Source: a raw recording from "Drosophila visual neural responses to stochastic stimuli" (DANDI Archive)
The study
The authors alter ion channel expression in single cell types of the fly motion-detection circuit and image neurons in the optic lobe of living Drosophila viewing visual stimuli, to ask how the timing of excitatory and inhibitory inputs relates to the speed tuning of motion detection.

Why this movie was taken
It is one of many recordings in the collection, not selected for what it shows. By its label (T4T5_GC6f_Slo_RandomGratings) it is a genetic control: a female with the slo overexpression transgene but no target cell type. Direction-selective T4 (light edges) and T5 (dark edges) neurons carry GCaMP6f, brighter when calcium rises. Left: fluorescence, fixed contrast. Right: dF/F against each pixel's 25th percentile in this clip, black -87.6%, white +537.0%. The clip covers 0 to 59.69 s, 195 frames, each averaging 4 raw frames (stated rate 13 Hz; the series header's 3 Hz is taken to be an error), so faster events are blurred. Frames appear already motion-corrected, which can leave jumps and black margins; 64 raw frames were moved back. Bleaching is uncorrected. Stripes or uniform flicker are probably stray stimulus light. Scale and orientation are not recorded. The session included random gratings, but stimulus type and times in this clip are not stored.

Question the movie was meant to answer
How does T4 and T5 calcium behave during visual stimulation in a control fly, for comparison with flies whose circuit neurons were manipulated?

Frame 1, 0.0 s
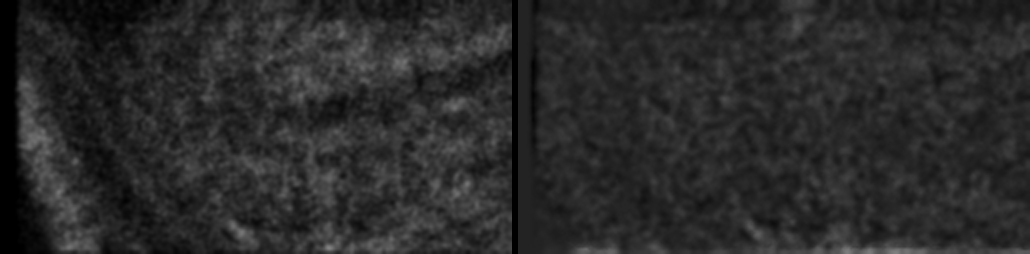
T4 and T5 neurons are the fly's first strongly direction-selective cells, and here they carry GCaMP6f, so brightness reports their calcium. From other work, T4 dendrites in the medulla's innermost layer compare light-edge signals from neighbouring columns, while T5 dendrites in the outer lobula do so for dark edges. Delayed and fast excitation and inhibition combine so that motion in one direction depolarises the cell and opens calcium channels. Their axons sort into four lobula plate layers, one per cardinal direction. Slo is a calcium-activated potassium channel that can shape the timing of input neurons. This fly has the transgene but no target cell type, so its responses should serve as the comparison for manipulated flies.

The broad, faintly banded neuropil is probably the lobula plate, its dark seam perhaps a boundary between layers. The curved strip beyond a dim gap is probably a dendritic layer, in the medulla or lobula, but orientation is unrecorded.

The population now sits near resting calcium: dF/F is low and grainy across the neuropil, with no layer or column standing out, and the close-up shows only noise-like mottling. One small patch near the lower margin is slightly raised, perhaps a few active terminals; the bright rim below it may be a registration artefact.

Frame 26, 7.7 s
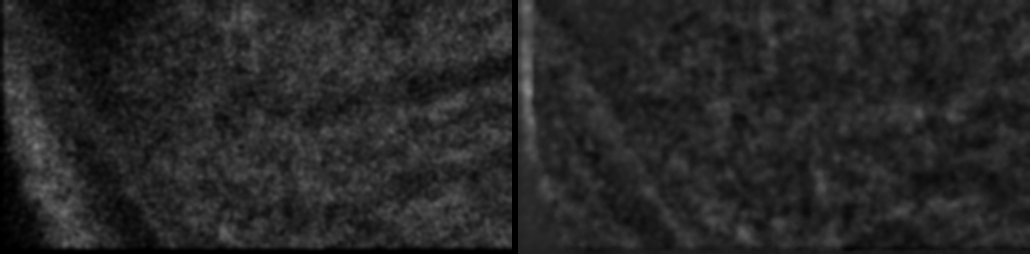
T4 and T5 show no clear calcium response over this interval; the main event is probably a movement of the brain itself. dF/F stays low and grainy until about 3.7 s. Near 5.2 s it abruptly takes on the shape of the anatomy, with the curved strip, dark seam and rounded dark profiles all outlined, while raw fluorescence does not rise. Calcium entry should brighten active terminals, whereas tissue displaced in depth or sideways swaps bright neuropil for dark gaps. The fly probably moved, pulling the optic lobe partly out of the imaging plane.

The pattern has faded by now but not vanished, and the seam and streaks are arranged differently from the start, so a slightly different slice of neuropil is probably being sampled. That weakens my reading of the seam as a layer boundary: it may instead be an unlabelled process, such as a tangential-cell branch or trachea. The small lower patch flickers without a sustained rise, so it is not good evidence of active terminals.

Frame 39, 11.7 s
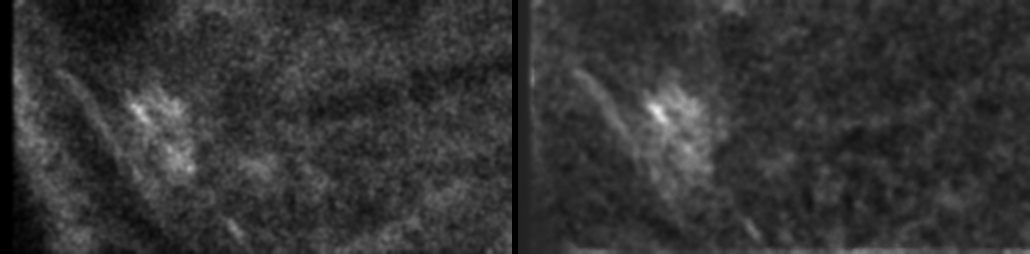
A few T4 or T5 cells now show their first convincing calcium rises. A small cluster of terminals far from the gap, outlined by a dark rim, starts to brighten at 9.5 s, peaks near 10.2 s at almost twice its resting raw signal, and is gone by 11.1 s. A second spot nearer the field's edge rises with it at 10.2 s. A different, stronger patch then appears beside the dim gap at 11.7 s, having been at baseline 0.3 s earlier. All rise in raw fluorescence as well as dF/F while most of the neuropil stays quiet, unlike the anatomy-shaped change near 5.2 s. Neighbouring T4/T5 terminals in a layer serve neighbouring points in visual space, so local drive to a few columns could produce such patches. Other flies recorded with this protocol also become active at both of these moments, which makes visual drive likelier than spontaneous firing, although the stimulus log is missing.

A thin neurite along the gap and a short segment farther down brighten with the second patch. Both were faintly visible at 8.9 s without it, so tissue movement may add to their appearance. The upper part of the curved strip also rises slightly in raw signal at 11.7 s. Whether the neurite feeds the patch is unresolved.

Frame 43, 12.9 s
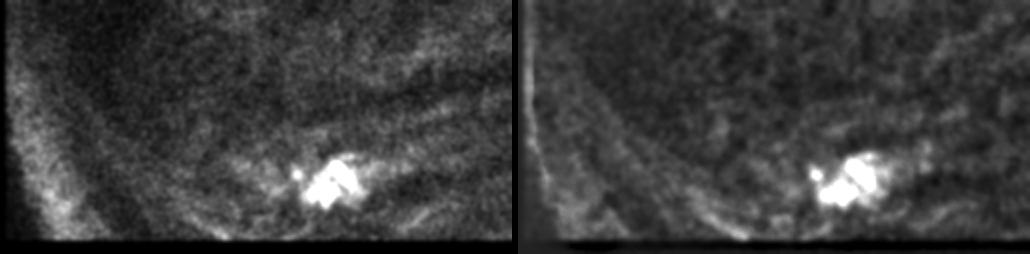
A wave of calcium activity is sweeping through neighbouring T4/T5 terminals. The patch beside the gap at 11.7 s was its start: by 12.0 s the activity has shifted and strengthened, and over the next 0.9 s it recruits terminals progressively farther from the gap while those behind fade. By 12.9 s a compact cluster exceeds the dF/F ceiling. The dark seam stays nearly in place, so brain movement cannot carry the patch this far, although the widening lower margin shows some drift. A separate group at the upper margin, beyond the seam's near end, flares to nearly three times rest at 12.0 s and fades by 12.6 s, so more than one band of terminals responds.

The curved strip lights up in parallel to about three times its resting brightness, its bright zone moving down from 12.0 to 12.6 s, then fading. This supports it being a dendritic layer. Because columns map visual space, an edge crossing the eye would probably drive dendrites and terminals in such a matched sequence. Other control flies recorded with this protocol show a wave in the same direction at the same time in the clip, which strongly favours a visual stimulus over spontaneous firing.

The short lower neurite segment flares at 12.3 s, so calcium, not just movement, probably brightened it; it may be an axon bundle.

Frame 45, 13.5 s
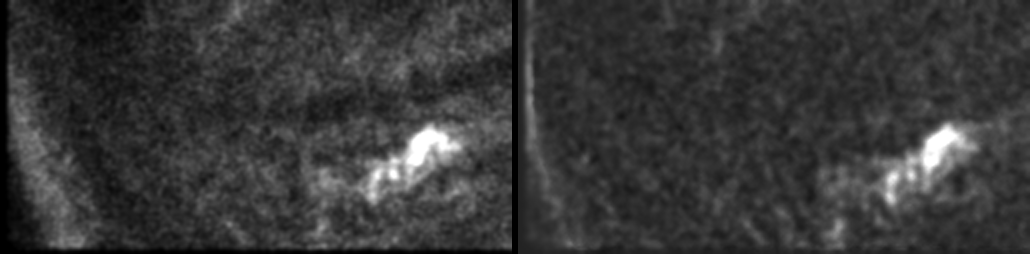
The wave of calcium moves on to T4/T5 terminals still farther from the gap, and those it leaves behind recover quickly. The compact cluster that exceeded the ceiling at 12.9 s has fallen to a dim, mottled remnant by 13.2 s, while a new front has lit up ahead of it; by 13.5 s the front has moved again, by a similar step. Decay over a few hundred milliseconds fits GCaMP6f reporting brief calcium entry that is then cleared, so each terminal probably fires only while a local stimulus crosses its receptive field.

Activity keeps to a narrow oblique band separated from the dark seam by quieter neuropil, drawing closer to the seam only toward its far end. A stimulus that drives one such band and spares its neighbours is what a single lobula plate layer would give, though the seam itself is not the band's edge. Behind the front, short beaded streaks cross the band, perhaps individual terminals or columns.

The curved strip shows no new active zone; its matching wave may have left the field. The neurite along the gap fades as tissue and margin shift, so movement may explain that.

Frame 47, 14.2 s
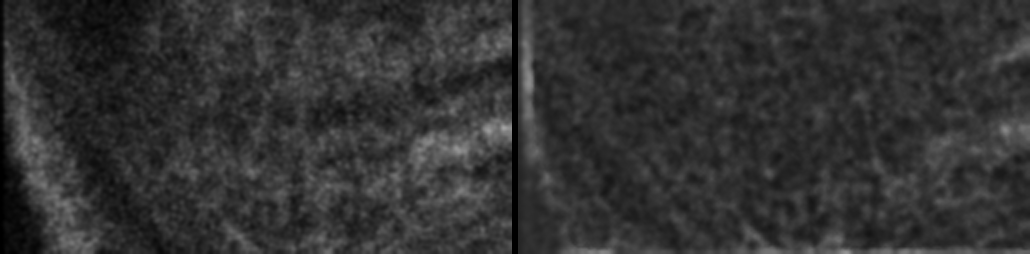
The wave of calcium is leaving this group of T4/T5 terminals, and the population is returning to rest. The cluster that led at 13.5 s loses most of its signal within 0.3 s and is close to baseline by 14.2 s, when the beaded streaks behind it have also gone. By 13.8 s a weaker rise reaches along the same band to the edge of the field, where the last activity remains. The front has probably moved out of view, but no terminal there matches the earlier peaks, so the drive may also be weakening.

A faint band on the far side of the dark seam rises at 13.8 s and thins to a streak by 14.2 s. It could be weak activity in a neighbouring lobula plate layer, but the streak follows the seam's border. The margins and curved strip shift at the same time, so brain movement is at least as likely, and could also exaggerate the speed of the calcium decay.

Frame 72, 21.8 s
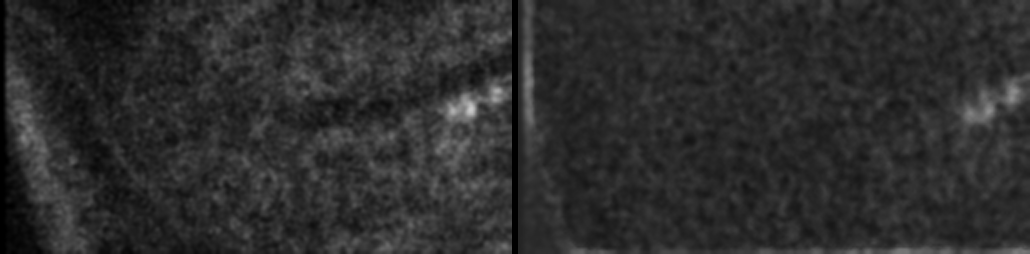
A separate row of T4/T5 terminals, pressed against the seam's border, is active now, and this is its second episode. Two or three spots there light up from 15.1 to 15.7 s, peaking at 15.4 s, are back at baseline through 17.8 s, and return in nearly the same places from 21.5 s, at about twice their resting raw signal by 21.8 s. The earlier wave ended deeper in the band, farther from the seam, so these are probably different terminals, perhaps in another lobula plate layer and tuned to another direction. Their recurrence while neighbours stay quiet suggests the same few columns were driven twice, but spontaneous firing remains possible.

Near the upper end of the gap, two spots rise abruptly at 18.5 s, one drawn out into a short curved process like a terminal with its axon, and a terminal near the field's far edge rises with them. The two upper spots flicker and fade by about 20 s. The brain shifts strongly only at 19.7 to 20.0 s, more than a second after they appear, and raw signal nearly doubles, so local calcium entry is the likely cause. The outline of the gap in dF/F at 19.4 to 20.6 s is the movement.

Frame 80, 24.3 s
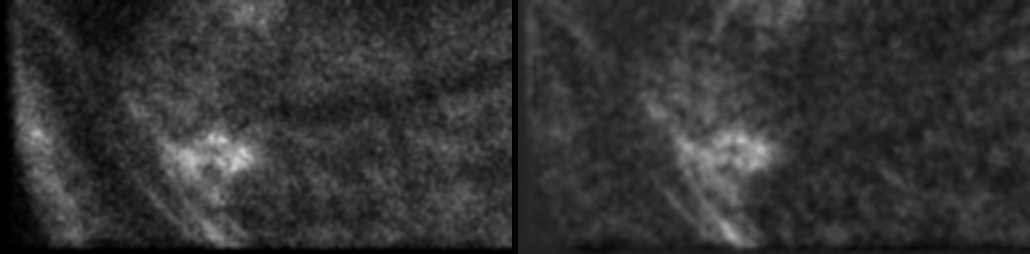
A second wave of calcium starts among T4/T5 terminals beside the gap, about 12 s after the first began there. The area is at baseline at 23.4 s and a small spot rises at 23.7 s. By 24.0 s a mottled cluster is active, and 0.3 s later the strongest activity lies farther down and away from the gap, with only a diffuse remnant behind. Stationary landmarks shift far less, so different terminals are probably being recruited in turn. Other control flies recorded with this protocol show a second wave in the same direction at this time, so a repeated visual drive is much more likely than chance firing.

Neurites along the gap brighten again, now as parallel strands reaching the cluster in raw fluorescence and dF/F. This second pairing makes an axon bundle supplying these terminals more likely, but the margins also shift. The curved strip brightens by only about a third, against roughly threefold in the first wave, so matching dendritic activity is doubtful.

The row at the seam is strongest at 22.5 s, when spots farther from the seam also light briefly, and stays intermittently raised to 24.0 s. Its second episode therefore lasted about 2.5 s and overlaps the start of the wave.

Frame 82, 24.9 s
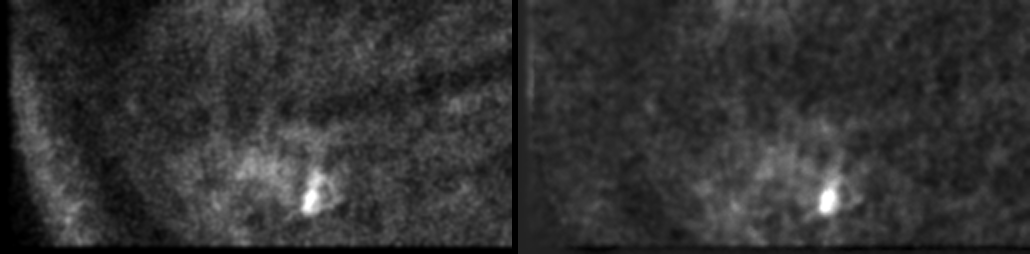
The second wave of calcium is now established, recruiting T4/T5 terminals step by step away from the gap, as the first did. The cluster beside the gap gives way at 24.6 s to a loop of active terminals farther along. By 24.9 s that loop has faded to a diffuse remnant, and a compact spot ahead of it exceeds the dF/F ceiling, with fine branches beside it that may be parts of one or a few terminal arbors. The seam barely moves, so tissue drift cannot explain this advance. The repeated path and a similarly intense, focal peak about a second after onset strengthen the case for a recurring moving stimulus, though its timing is unknown.

The neurites along the gap dim by 24.6 s and stay dim although the margin shifts back by 24.9 s. That favours calcium clearing from axons over sideways movement, but not over a change in depth.

The row at the seam is still weakly raised at 24.6 s, at about one and a half times its resting raw signal with the tissue close to its resting position, so the earlier row is probably firing weakly for the last time.

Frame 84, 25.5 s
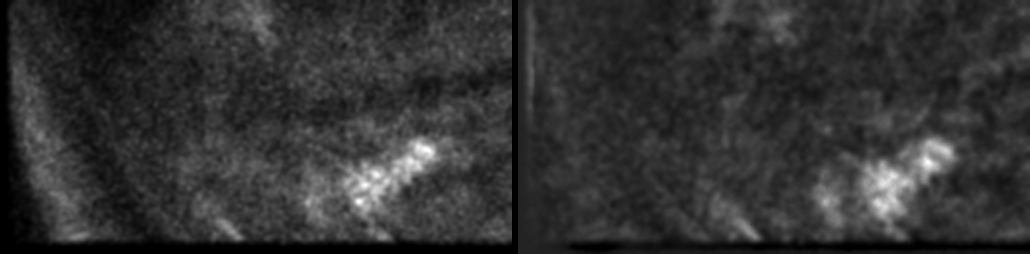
The second wave of calcium spreads into T4/T5 terminals farther from the gap, and its front broadens from one focal spot into a row of active terminals. At 25.2 s the compact spot is still at the dF/F ceiling and in the same place while a mottled cluster lights up ahead of it. By 25.5 s the spot is a dim remnant, the cluster has strengthened, and activity extends obliquely toward the seam. This overlap fits successive recruitment with GCaMP6f decaying behind, as in the first wave; one shifting patch of tissue would not produce it. A moving edge activating neighbouring columns together remains the likely drive.

The short lower neurite segment flares again at 25.2 s, when movement also outlines the gap, but persists at 25.5 s after those outlines fade. That supports calcium in an axon bundle, although its flare comes later relative to wave onset than before. A second, similarly angled streak appears below the active cluster, perhaps another axon.

The curved strip stays within about a quarter of its resting brightness, although the first wave lit it threefold along the same terminal path. In other work, T4 and T5 dendrites occupy separate layers while their axons share the lobula plate (PMC6361130), and T4 prefers light edges, T5 dark ones (PMC5582866). The strip may therefore hold only one of the two types, with this wave driven by an edge of the other contrast.

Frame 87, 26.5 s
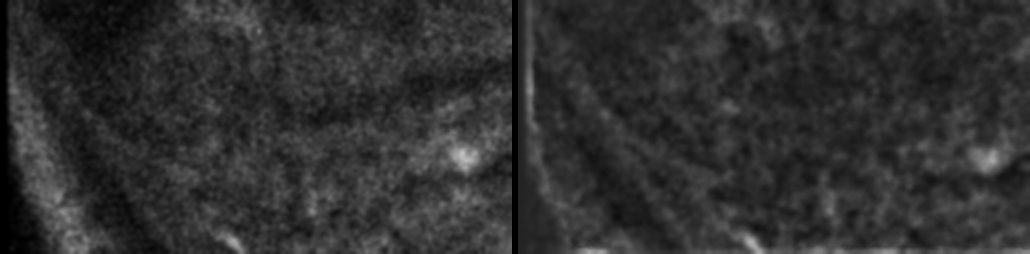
The second wave of calcium reaches the far end of its path and dies down, leaving most T4/T5 terminals near rest. By 25.8 s the mottled cluster has lost most of its signal, while activity continues obliquely toward the seam as a ring of active membrane and a short streak ahead of it. The ring's dim centre may be an unlabelled process, such as a tangential-cell branch, with terminals around it. By 26.2 s the ring has faded and a compact spot leads farther along; at 26.5 s that spot is weaker but nearly in place, so the front has stopped advancing within view.

Both waves took about 2.5 s from the gap to this far region, which favours a repeated stimulus of similar speed.

The short lower neurite stays bright while the cluster fades, so it may not simply supply those terminals. Movement outlines the gap again at 26.5 s, making its late signal harder to read as calcium.

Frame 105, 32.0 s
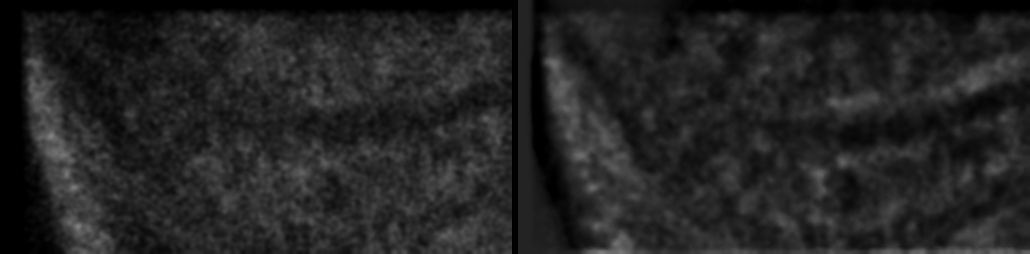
The T4/T5 terminals return to rest and stay there for several seconds. The far spot that ended the second wave is gone by 27.4 s, and no new patch advances through the neuropil up to 31.4 s. This silence suggests that the visual drive for these terminals is intermittent or currently outside their receptive fields or preferred direction.

Short branched neurites at the lower edge are still bright at 27.1 to 27.4 s, after the wave has ended, and weaken by 28.3 s. This further loosens their link to the wave's terminals.

The curved strip brightens slowly from 26.8 s, reaches nearly 1.8 times rest in its middle and lower parts at 28.3 to 28.9 s, and is back near rest by 31.1 s. No zone travels along it. From 27.4 s the rest of the tissue keeps its resting position and pattern, so a change in depth is a poor explanation and a weak, drawn-out rise of dendritic calcium is more likely. Because the terminals stay quiet, these dendrites may serve terminals outside this plane, or receive drive too weak to raise terminal calcium.

From 31.7 s the brain moves again: margins jump and dF/F outlines seam, strip and dark profiles, as at 5.2 s, while raw fluorescence does not rise. The raised streaks beside the seam at 32.0 s are therefore not good evidence of active terminals.

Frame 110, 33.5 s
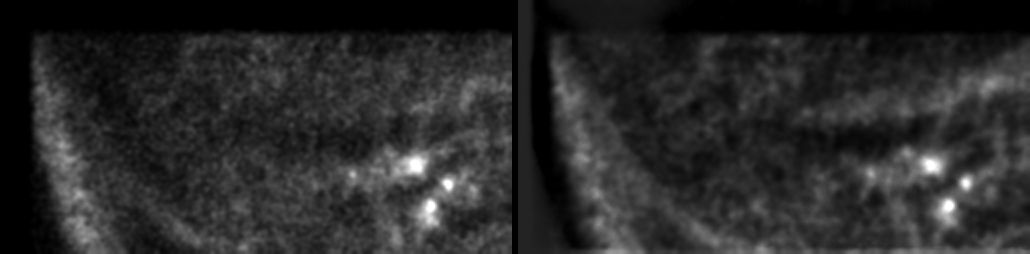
A third burst of calcium begins in T4/T5 terminals, this time at the end of the band farthest from the gap, where the earlier waves finished. These terminals are quiet through 32.6 s and barely raised at 32.9 s. By 33.2 s several spots and a short streak are active, and 0.3 s later three compact spots near the dF/F ceiling stand out in raw fluorescence too. The margins jump before this but shift little during it, so calcium entry, not movement, explains the spots.

Fainter activity now reaches toward the gap while the small streak and ring on the far side fade, hinting at recruitment in the opposite direction. If so, these are probably different T4/T5 cells, with another preferred direction, but two frames cannot establish that.

Across the seam, a streak peaks at 33.2 s and weakens as the spots peak. Its rise in raw signal strengthens the case for activity in a neighbouring lobula plate layer. The line appearing in the gap develops during the brain shift, so it may reflect a changed plane.

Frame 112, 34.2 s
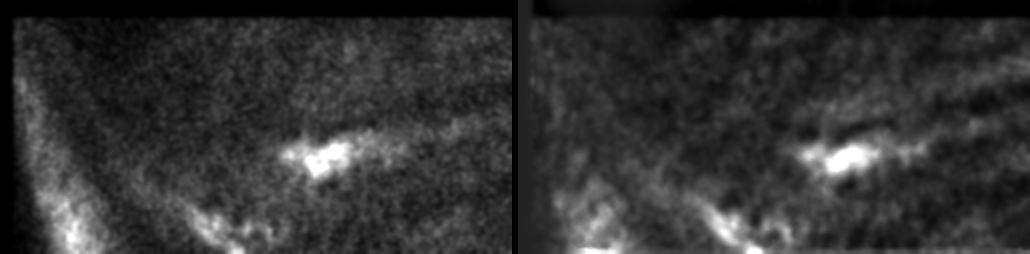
The third burst is now a wave running toward the gap, opposite to the first two. The three far spots have vanished by 33.8 s, replaced by a continuous row of active T4/T5 terminals along the seam's border. By 34.2 s the row's far end has faded and activity is concentrated in a cluster above the dF/F ceiling, nearer the gap. The margins jump at 33.8 s, but the seam shifts far less than the activity does. Movement may explain the spots' abrupt loss, but not the whole advance.

This wave hugs the seam, whereas the earlier ones ran deeper. In other work, adjacent lobula plate layers hold cells of opposite preferred direction, so a second T4/T5 subtype is probably responding to reversed motion.

At 34.2 s the lower neurite segment, its branches and the lower end of the curved strip also brighten in raw signal, suggesting axonal and dendritic calcium. If the strip is matched dendrites, its active zone should next move up, opposite to the first wave.

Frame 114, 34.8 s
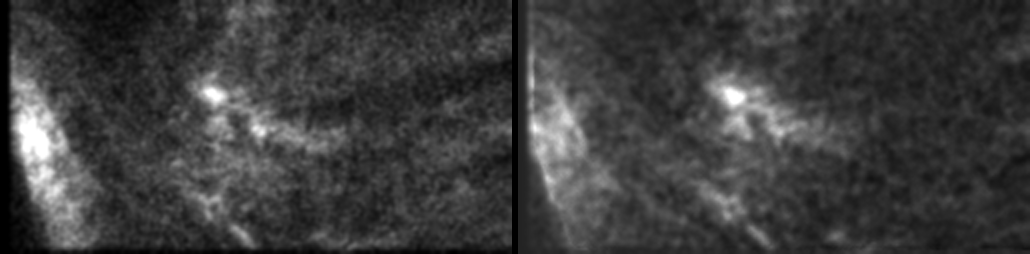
The third wave of calcium runs on toward the gap, recruiting T4/T5 terminals in reverse order to the first two. The cluster that exceeded the dF/F ceiling at 34.2 s is a diffuse, mottled patch nearer the gap by 34.5 s. By 34.8 s a compact spot leads close to the gap, with a dim tail of recovering terminals behind it. The 34.5 s frame looks smeared and the margins jump, so movement probably lowers that peak.

The curved strip passes the test set earlier: its active zone climbs from the lower end to partway up, while the strip's outline shifts much less. Reversal in both places strengthens the case that the strip holds matched dendrites following motion in the opposite direction. In other work, dendrites of opposite T4/T5 subtypes share a layer while their axons separate, which would explain one strip serving both waves.

The lower neurite and its branches weaken by 34.8 s but are still about one and a half times as bright as at rest while the front peaks near the gap, so they may be linked to these terminals.

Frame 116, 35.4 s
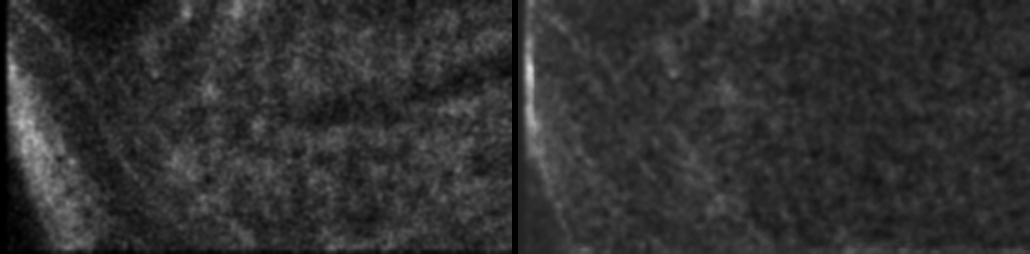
The third wave of calcium ends at the gap, and these T4/T5 terminals return to rest. The leading spot dims almost in place by 35.1 s, with a short stalk below it, while its tail of recovering terminals nearly vanishes. A curved streak lights up closer to the gap, perhaps the last terminal or axon recruited, and by 35.4 s only a small spot of it remains. The group at the upper margin that flared in the first wave also peaks again at 35.1 s, at about twice rest. In view, the wave ran from the far end to the gap in about 2 s, close to the earlier waves' duration, which fits reversed motion at a similar speed.

The curved strip completes its own wave: at 35.1 s its upper half is still more than twice as bright as at rest in raw signal while its lower end has fallen back, and by 35.4 s the whole strip is dimming, last at the top. The tissue is then close to its resting position, so this is probably dendritic calcium reaching the strip's upper end and then clearing, more slowly than in the terminals, although the bright rim at the very edge in dF/F is partly a shift.

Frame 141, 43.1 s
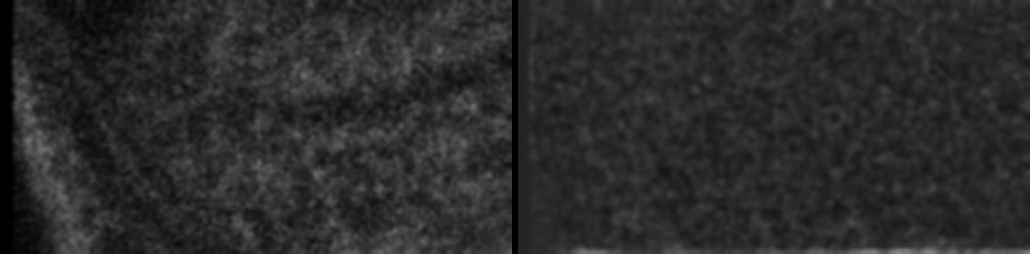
T4 and T5 return to rest after the third wave, apart from one local burst of calcium. The curved strip, still raised at 35.4 s when most terminals were quiet, is close to rest by 36.3 s, so dendritic calcium outlasted that of the terminals.

At 37.2 s a compact cluster of terminals far from the gap lights up and stays active to 38.5 s, at about twice its resting raw signal. A smaller spot nearer the seam and the edge of the field strengthens from 37.8 s and is the last to remain at 38.8 s; both are quiet at 39.1 s. The seam hardly moves, so calcium entry is the cause. Activity thus passes outward along the far part of the path of the first two waves, but nothing precedes it nearer the gap. The same two sites were active near 10 s. Two other control flies also show a few active terminals at about this time, so a local stimulus that reaches only these columns is more likely than spontaneous firing.

From 39.4 to 43.1 s no response appears, which again suggests intermittent or ineffective visual drive.

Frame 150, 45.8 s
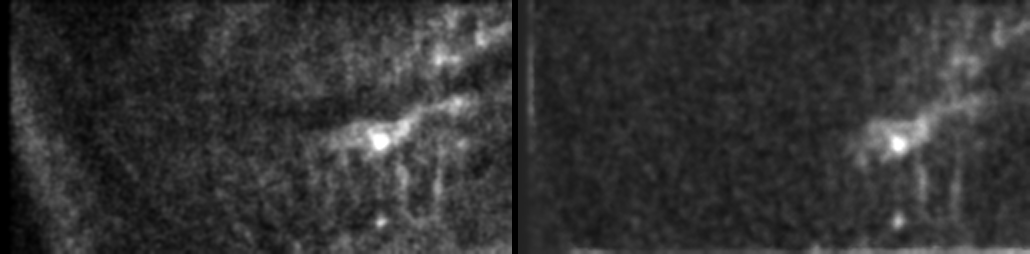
A fourth burst of calcium begins after about two more seconds of rest. T4/T5 terminals are silent through 44.9 s. At 45.2 s a row on the far side of the seam leads, at the end farthest from the gap, and by 45.5 s rows on both sides of the seam are active. By 45.8 s the lower row's front has moved toward the gap, ending in an intense compact spot, as activity behind it weakens. The seam barely moves, so calcium entry is the cause. The start and direction resemble the third wave, which also opened with activity on both sides of the seam, suggesting the same motion has returned, though these frames cannot yet confirm a full wave.

Activity on both sides weakens my idea that the seam separates layers of opposite preferred direction. It may instead be an unlabelled tangential-cell branch flanked by terminals of one subtype.

Two thin parallel neurites light up beneath the row and fade as the front passes, while a lower spot, almost directly beneath the new front, brightens. These are probably axons recruited column by column with their terminals. The curved strip shows no matching zone yet.

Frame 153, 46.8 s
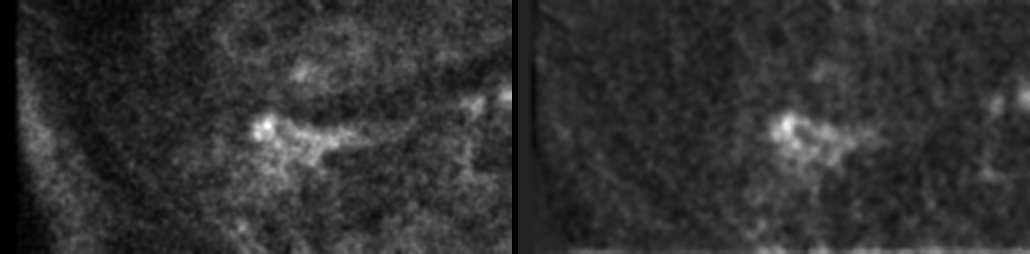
The fourth burst is now a wave running toward the gap, confirming that T4/T5 terminals are again recruited in the third wave's direction. By 46.2 s the compact spot has given way to a hooked row of intense activity ahead of it. The brightest terminals advance less at 46.5 s while fainter ones light up ahead, and by 46.8 s a small spot leads there with a mottled, fading cluster behind. The tissue shifts far less than the front moves. The wave keeps to the same band beside the seam as the third, well apart from the deeper band used by the first two, which fits two layers of opposite preferred direction.

A thin neurite rises from the lower edge to the hook at 46.2 s, is clearer beside a fainter branch at 46.5 s, and fades by 46.8 s. This continuity suggests axons supplying these terminals.

Terminals at the far end brighten again from 46.5 s with a thread beneath. They sit where the row at the seam fired at 15.4 and 21.8 s, so this is probably that local group responding again.

The curved strip stays near its resting brightness, although the third wave lit it threefold and the tissue now matches its resting position. If the strip holds dendrites of only T4 or only T5, this edge probably has the other contrast.

